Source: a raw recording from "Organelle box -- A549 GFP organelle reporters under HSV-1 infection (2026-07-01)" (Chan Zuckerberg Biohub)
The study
Live human lung adenocarcinoma A549 cells, each well carrying one GFP-tagged organelle marker, were left uninfected or given mCherry-tagged herpes simplex virus 1 at MOI 3, and imaged by spinning-disk confocal every 3 h. The collection pairs organelle reporters with label-free phase, virus and DNA signals.

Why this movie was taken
It is one of 9 uninfected control fields from well A6, for comparison with 16 infected fields from well B6 with the same marker. No virus was added here. Top left: GFP-CLTA, marking clathrin-coated vesicles (maximum projection, which may not span the cells' whole depth). Top right: phase reconstructed from brightfield, one plane. Bottom left: viral mCherry channel, one plane. Bottom right: Hoechst (DNA), one plane. Scale 0.351 µm per pixel. Seven frames: 0, 3, 6, 9, 12, 15 and 18 h, counted from virus addition to the infected wells. Cells can move, divide or detach unseen between frames. Fluorescence is shown with gamma 0.7 and fixed contrast; the brightest parts can saturate. Bleaching, drift and focus are uncorrected. Fields of one well may overlap and are not independent replicates. The field was not chosen for its content and may be uneventful.

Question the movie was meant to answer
Without virus, how do the CLTA signal, cell appearance, nuclei and mCherry-channel signal behave over 18 h, if they change at all?

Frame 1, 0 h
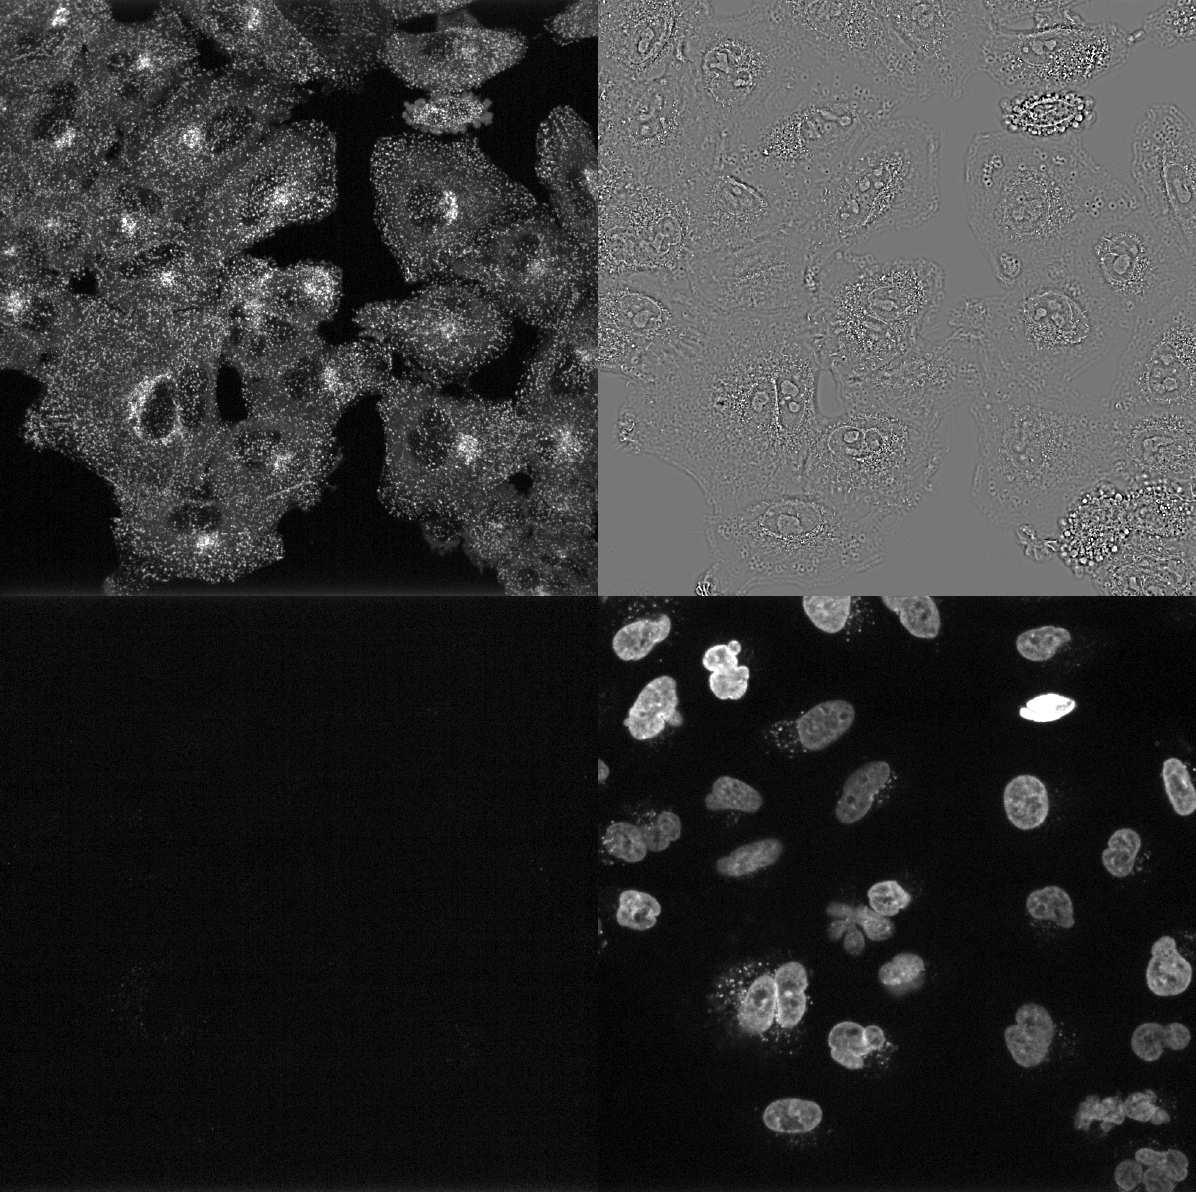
These A549 cells are running the normal clathrin cycle, with no virus present. Clathrin light chain A belongs to the triskelions that coat budding membrane. In other cells, plasma-membrane pits assemble and uncoat within about a minute, and larger plaques on the adherent surface within several [PMC2731173]; other coats form at the trans-Golgi network and endosomes. Frames 3 h apart therefore report the population's distribution, not single pits.

GFP-CLTA shows both pools: puncta are scattered to the margins of spread cells, and most cells also hold a dense cluster beside the nucleus, probably trans-Golgi and endosomal coats. One large binucleate cell instead wraps its pool around a nucleus. The cells form epithelial patches with open substrate left to migrate into, about 17% of the field.

Many nuclei are lobed or budded, and one is split into petal-like lobes, so abnormal nuclear shape exists here without infection. One contracted, knobbly cell has intensely compact DNA, suggesting apoptosis, though mitosis is not excluded. Hoechst puncta beside some nuclei probably mark dye or autofluorescent material in lysosomes; mitochondrial DNA is less likely. The mCherry channel is essentially dark. Its faint specks are densest in the puncta-rich binucleate cell, also occur in a few other cells, and tend to coincide with the Hoechst puncta, favouring broad-spectrum autofluorescence. The control will show which later changes arise from growth, movement, death or repeated imaging alone.

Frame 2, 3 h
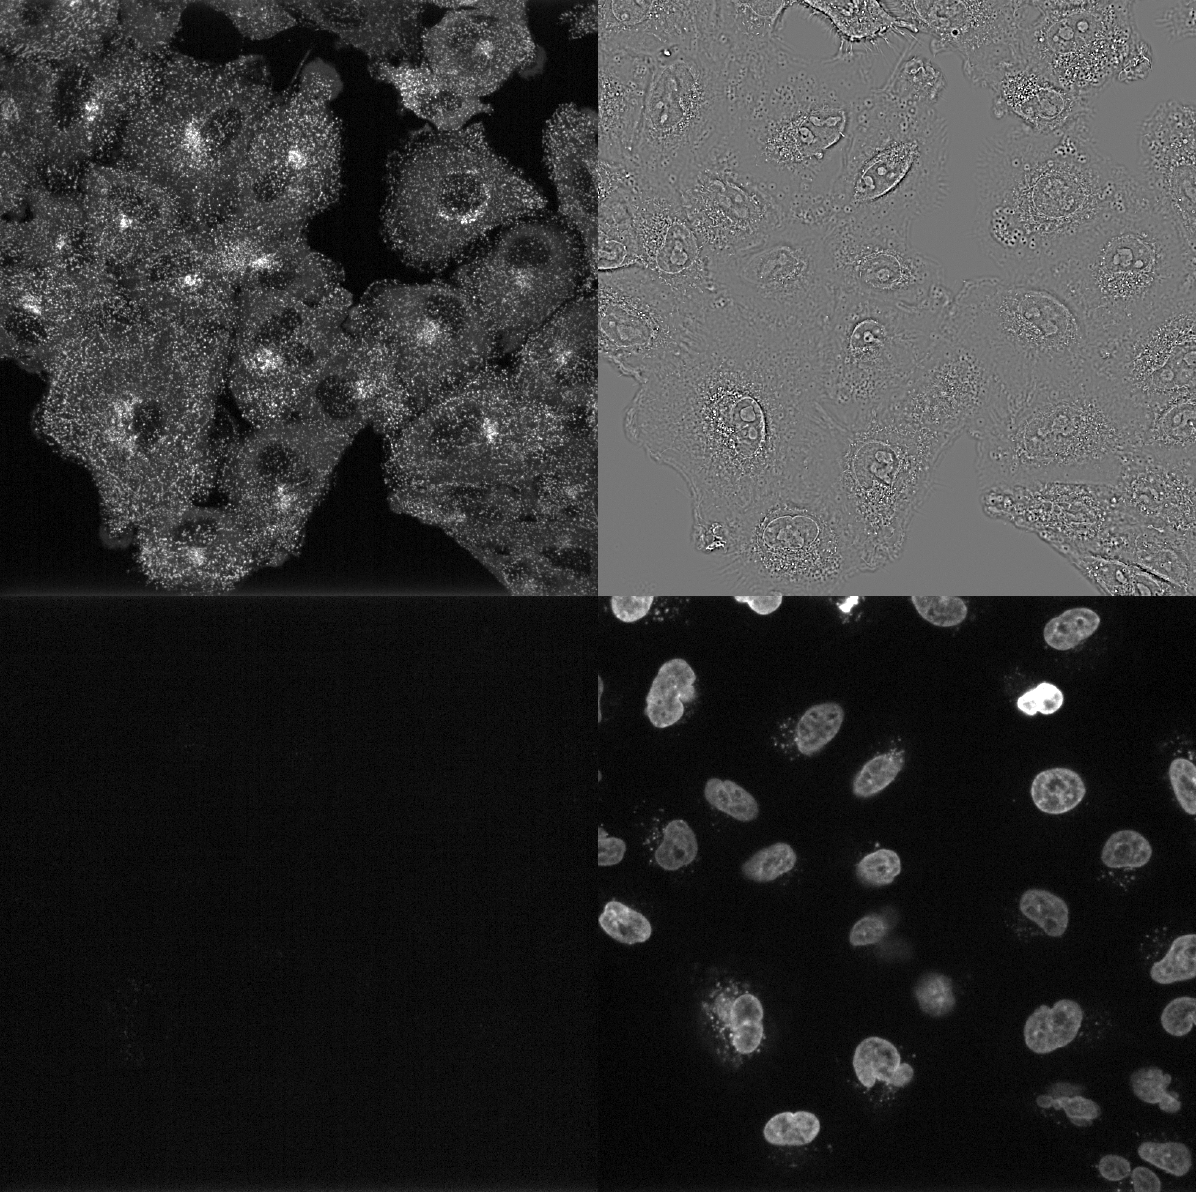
The cells are migrating and re-spreading, and they keep both clathrin pools while the central one is remodelled. The patches now touch where the channel between them was narrowest, but the upper opening stays wide, partly because a cell at the upper edge has pulled in; open substrate therefore falls only slightly, to about 16% of the field. GFP-CLTA puncta still reach the cell margins. The large binucleate cell now holds its ring of clathrin as a cluster beside the nucleus, while a cell in the neighbouring patch shows an arc around its nucleus instead of a compact cluster. Such switches probably follow Golgi, endosome and nuclear repositioning, so a perinuclear ring alone is not a sign of infection.

The contracted cell has extended again, and its bright DNA now forms rounded lobes with dark interiors; this weakens the earlier apoptosis reading, though its fate is open. The blebby lower patch is also flatter. The cell at the upper edge is newly contracted, with compact, irregular DNA and fine straight fibres running from its margin to the substrate. The fibres resemble the retraction fibres of mitotic rounding, so it is more likely dividing than dying, though the frame cuts it off. The petal-lobed and binucleate cells look simpler, partly because nuclei left the single focal plane. The mCherry channel remains dark, its faint specks still beside the puncta-rich cell.

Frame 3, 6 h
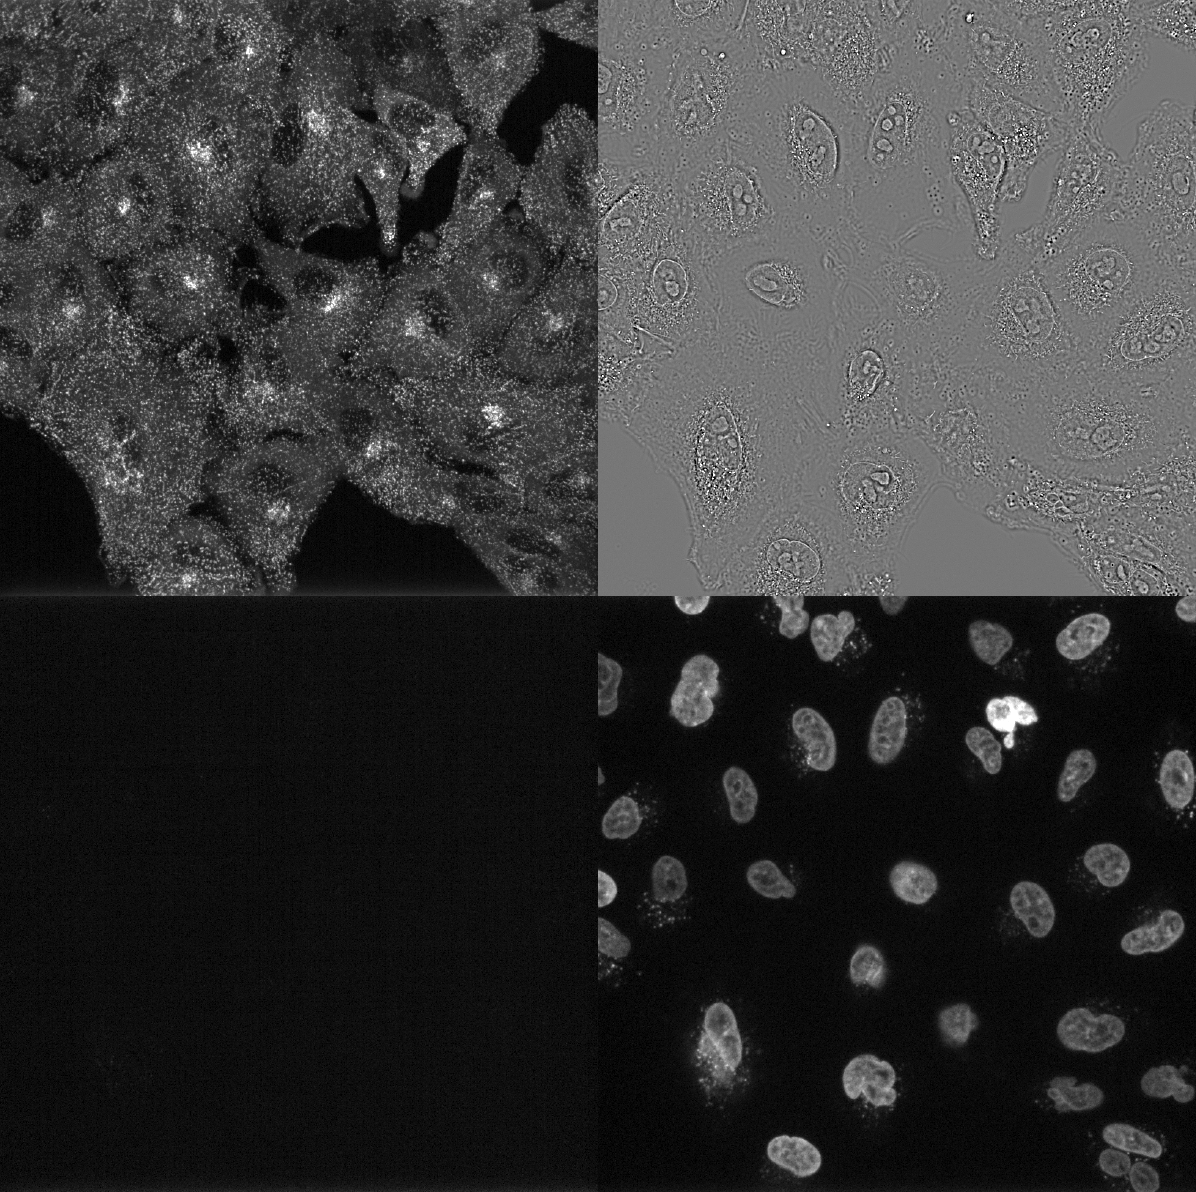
The cells are closing the gap between patches by migration, and the clathrin system persists while neighbours make contact. Most of the upper open substrate is now covered, leaving small gaps bordered by tapered and concave edges that suggest pulling as well as crawling. GFP-CLTA still marks peripheral puncta and perinuclear clusters. The cell with the clathrin arc has probably become the narrow cell near the remaining gap, with an elongated nucleus and a compact cluster; if so, its arc was transient. The large puncta-rich cell also narrows, its outer margin bowing inward and its cluster becoming straggly as the organelles rearrange.

The bright-DNA cell now has an irregular, multilobed nucleus with a small stalked bud, yet remains spread and retains clathrin puncta. Its nucleus has widened from about 160 to 210 µm² in the imaged plane, so the chromatin is probably loosening. Hours of this state fit poorly with ordinary mitosis or rapid apoptosis; an aberrant nucleus, perhaps after failed division, is more likely, though slow death remains possible. At the upper edge no compact DNA remains: the cells there are spread, with lobed interphase nuclei and clathrin clusters. This is consistent with the rounded cell having finished mitosis, but it cannot be tracked.

The mCherry channel stays essentially dark.

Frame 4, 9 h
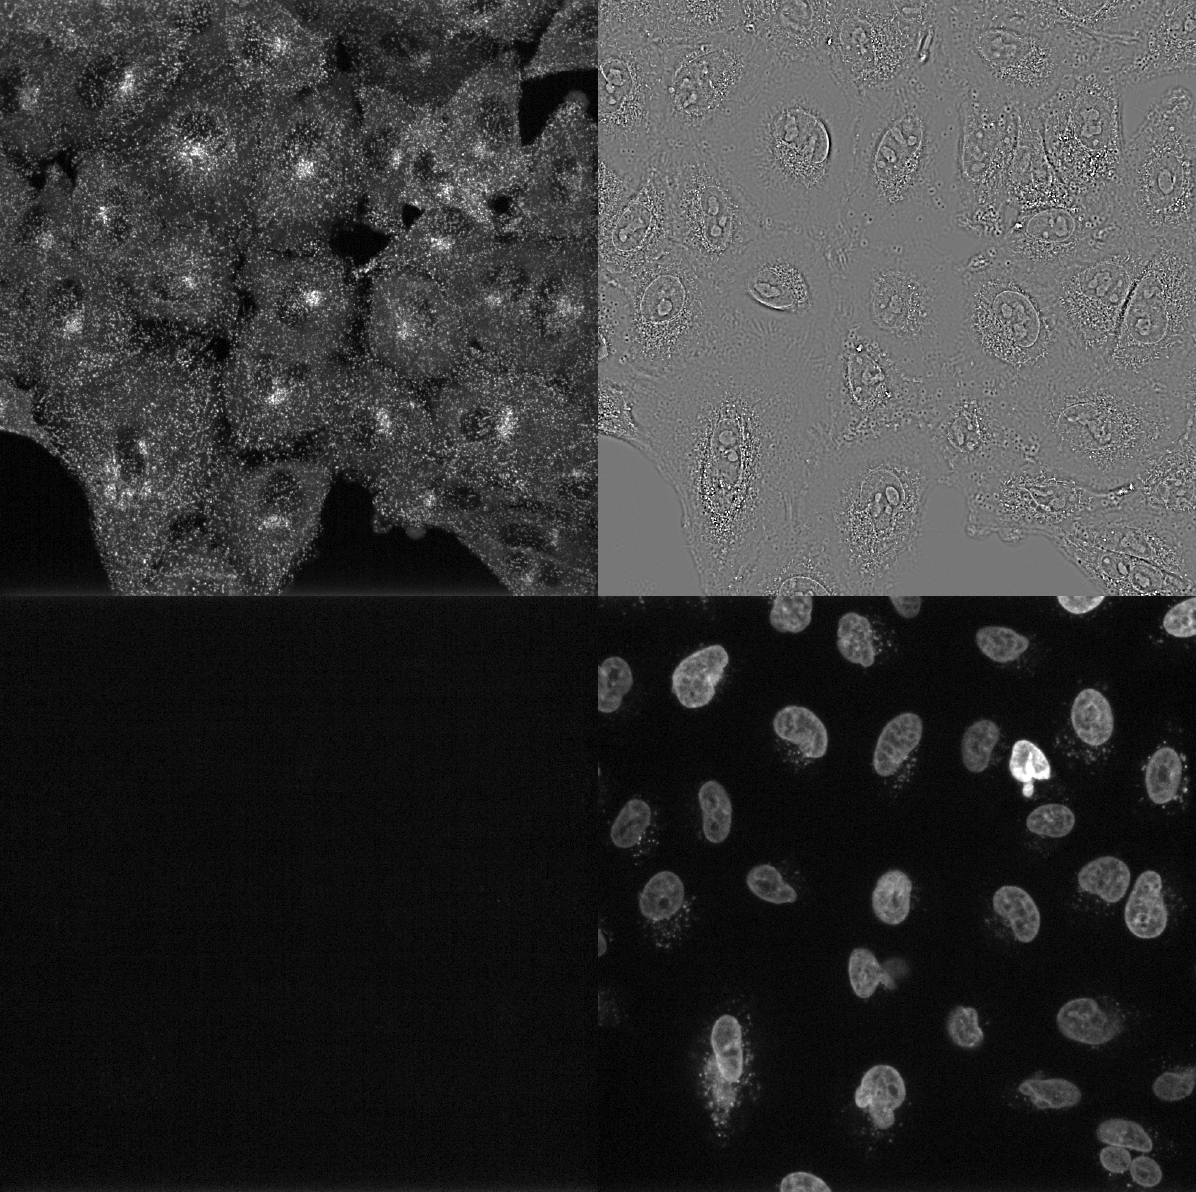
The cells finish most of the gap closure by spreading into it. The tapered cell beside the opening has broadened, and its bent nucleus has become a plain oval, consistent with less lateral squeezing. A neighbour from the far side, judging by nuclear positions, has moved into the opening, its nucleus now lying crosswise and its clathrin cluster alongside. Only small holes remain there, while the wide lower openings persist, probably because bridging is easiest where margins face each other closely.

GFP-CLTA keeps both pools through this rearrangement. In the large puncta-rich cell, the central pool now sits as separate patches flanking the nucleus, so its organelles are still redistributing.

The bright-DNA nucleus has drawn into a tighter cleft body but keeps its stalked bud. Such persistence supports a long-lived aberrant nucleus, though slow death remains possible. Another nucleus extends a blurred lobe out of the focal plane. No division is evident, and the mCherry channel stays dark.

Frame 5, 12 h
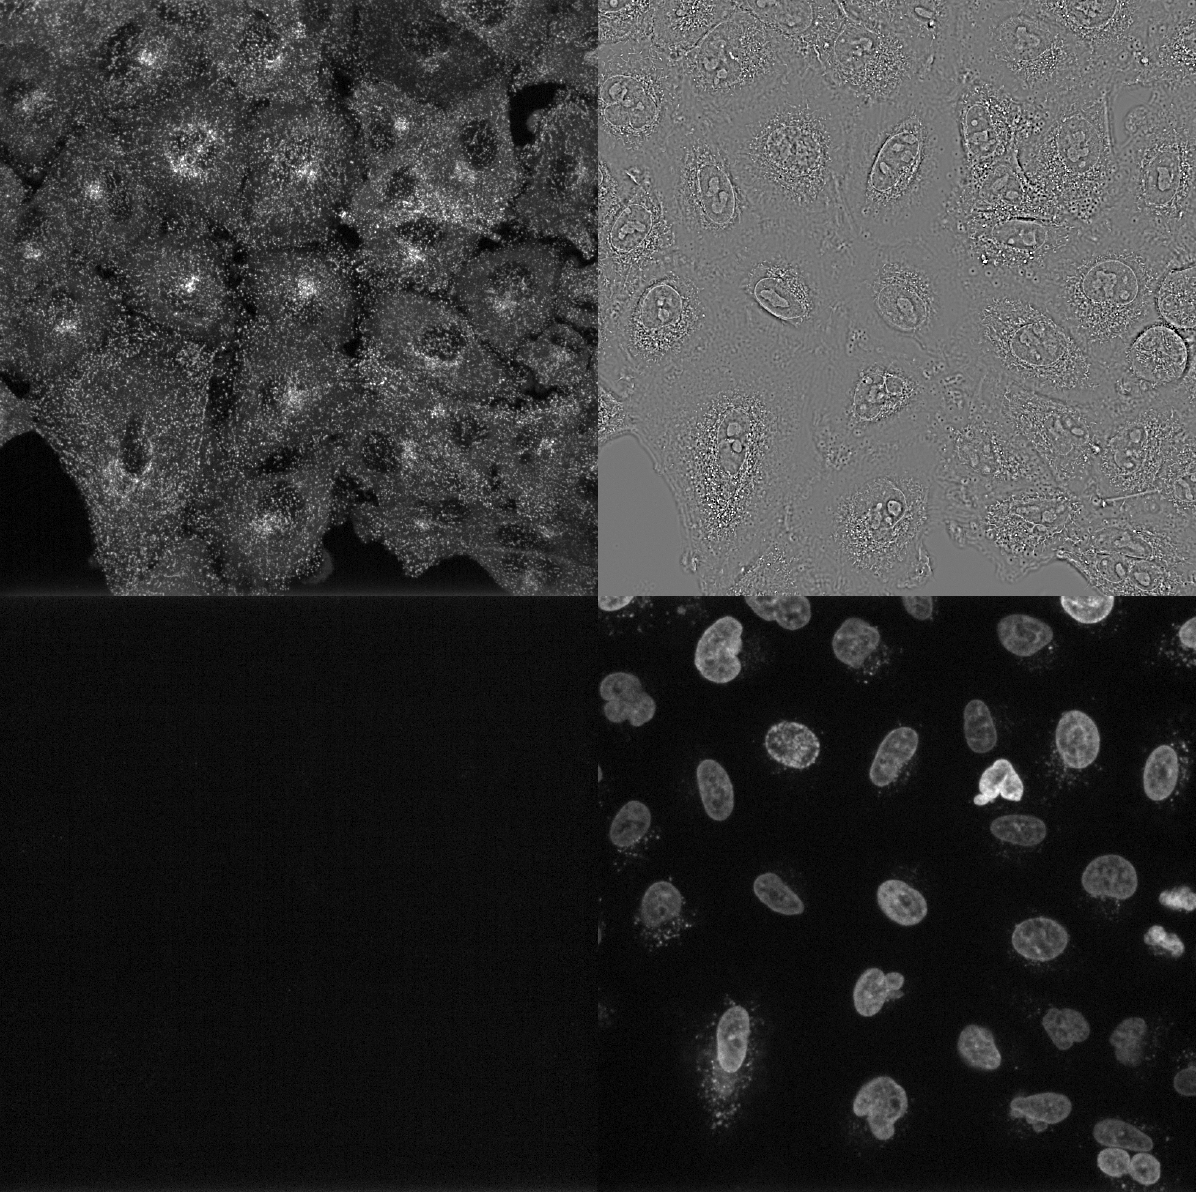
The cells are now proliferating as well as spreading. Near the right edge, two rounded cells lie side by side, each with a small, compact DNA mass. They are probably newly separated daughters of the large-nucleus cell seen there at 9 h, caught before their chromatin decondenses. Below them, two smaller, dimmer nuclei stand where one large nucleus was, suggesting a second division already back in interphase, though migration could contribute.

A third cell is probably entering mitosis: its kidney-shaped nucleus has rounded and its chromatin has become coarsely granular. Its compact GFP-CLTA cluster has loosened into patches around the nucleus, as expected when the Golgi breaks up before division. Loss of central clathrin compactness is therefore not specific to infection.

Most of the small gaps have closed, and the lower-middle opening has narrowed. The bright-DNA nucleus merely reorients its lobes and bud, further favouring a long-lived abnormality. The mCherry channel stays dark.

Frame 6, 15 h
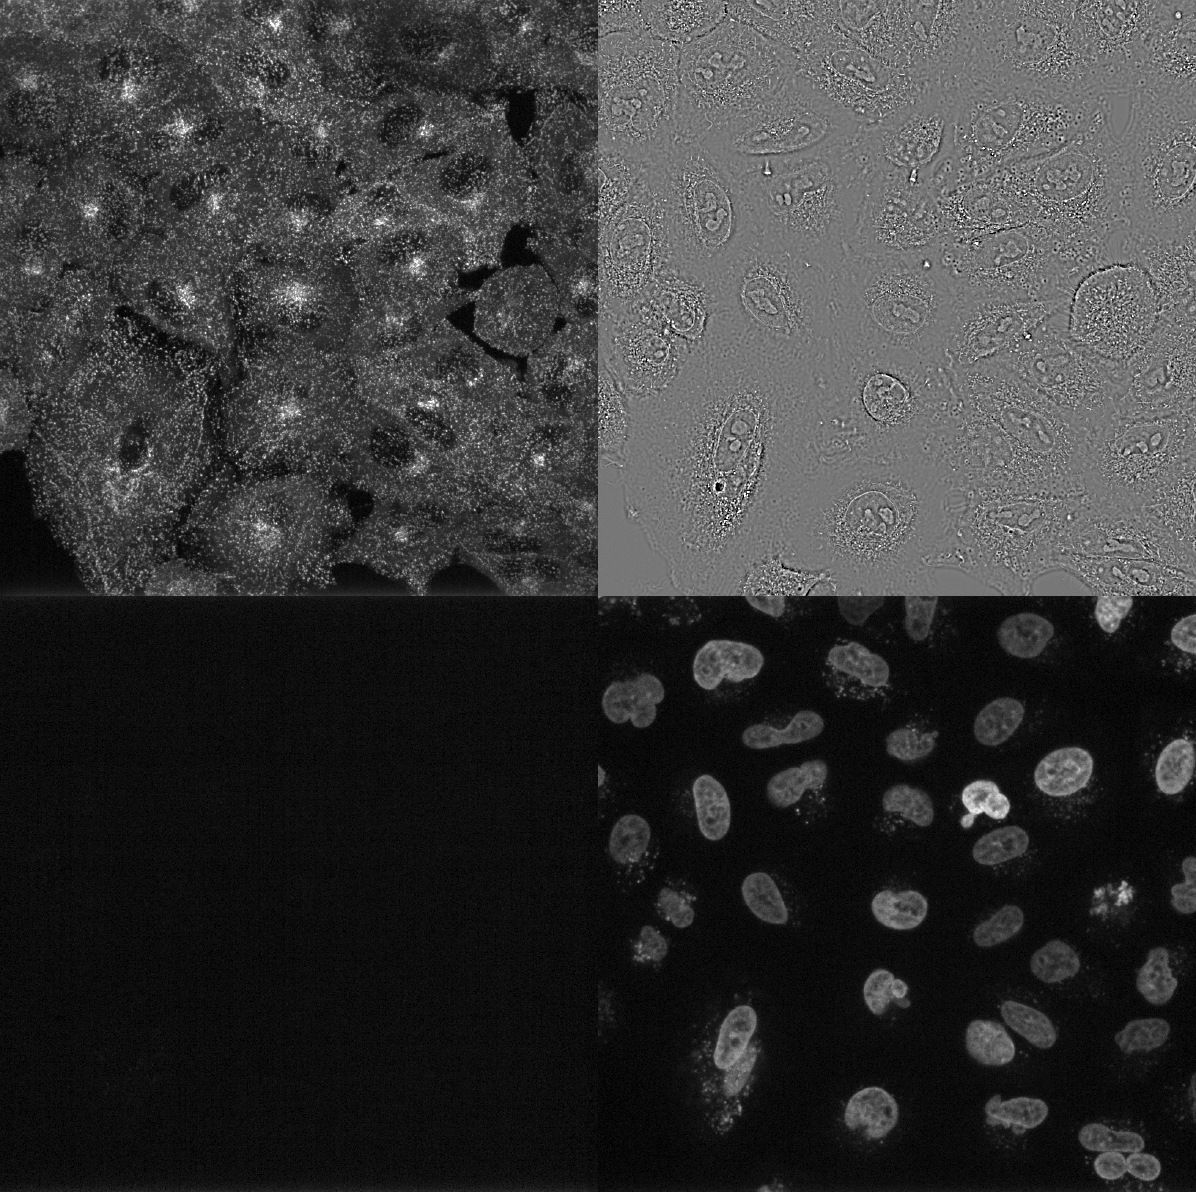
The cells have entered a burst of division. The granular nucleus suspected of entering mitosis at 12 h has been replaced by two smaller, dimmer nuclei, one dumbbell-shaped, supporting that reading. Each lies beside a compact GFP-CLTA cluster, so daughters probably rebuild their central trans-Golgi and endosomal coats within 3 h. At least three other single nuclei have likely also become pairs, judging by position and size, and the compact daughters near the right edge have decondensed into irregular nuclei.

Beside them, another cell is now in mitosis, probably prometaphase, with clumped, scattered chromosomes. It has rounded up and pulled away from its neighbours, reopening gaps; its clathrin puncta are dispersed without a central cluster. Rounding and temporary gaps are therefore normal here.

The puncta-rich cell again shows two nuclei, confirming that one had left focus. The bright-DNA nucleus keeps its bud, and the mCherry channel stays dark.

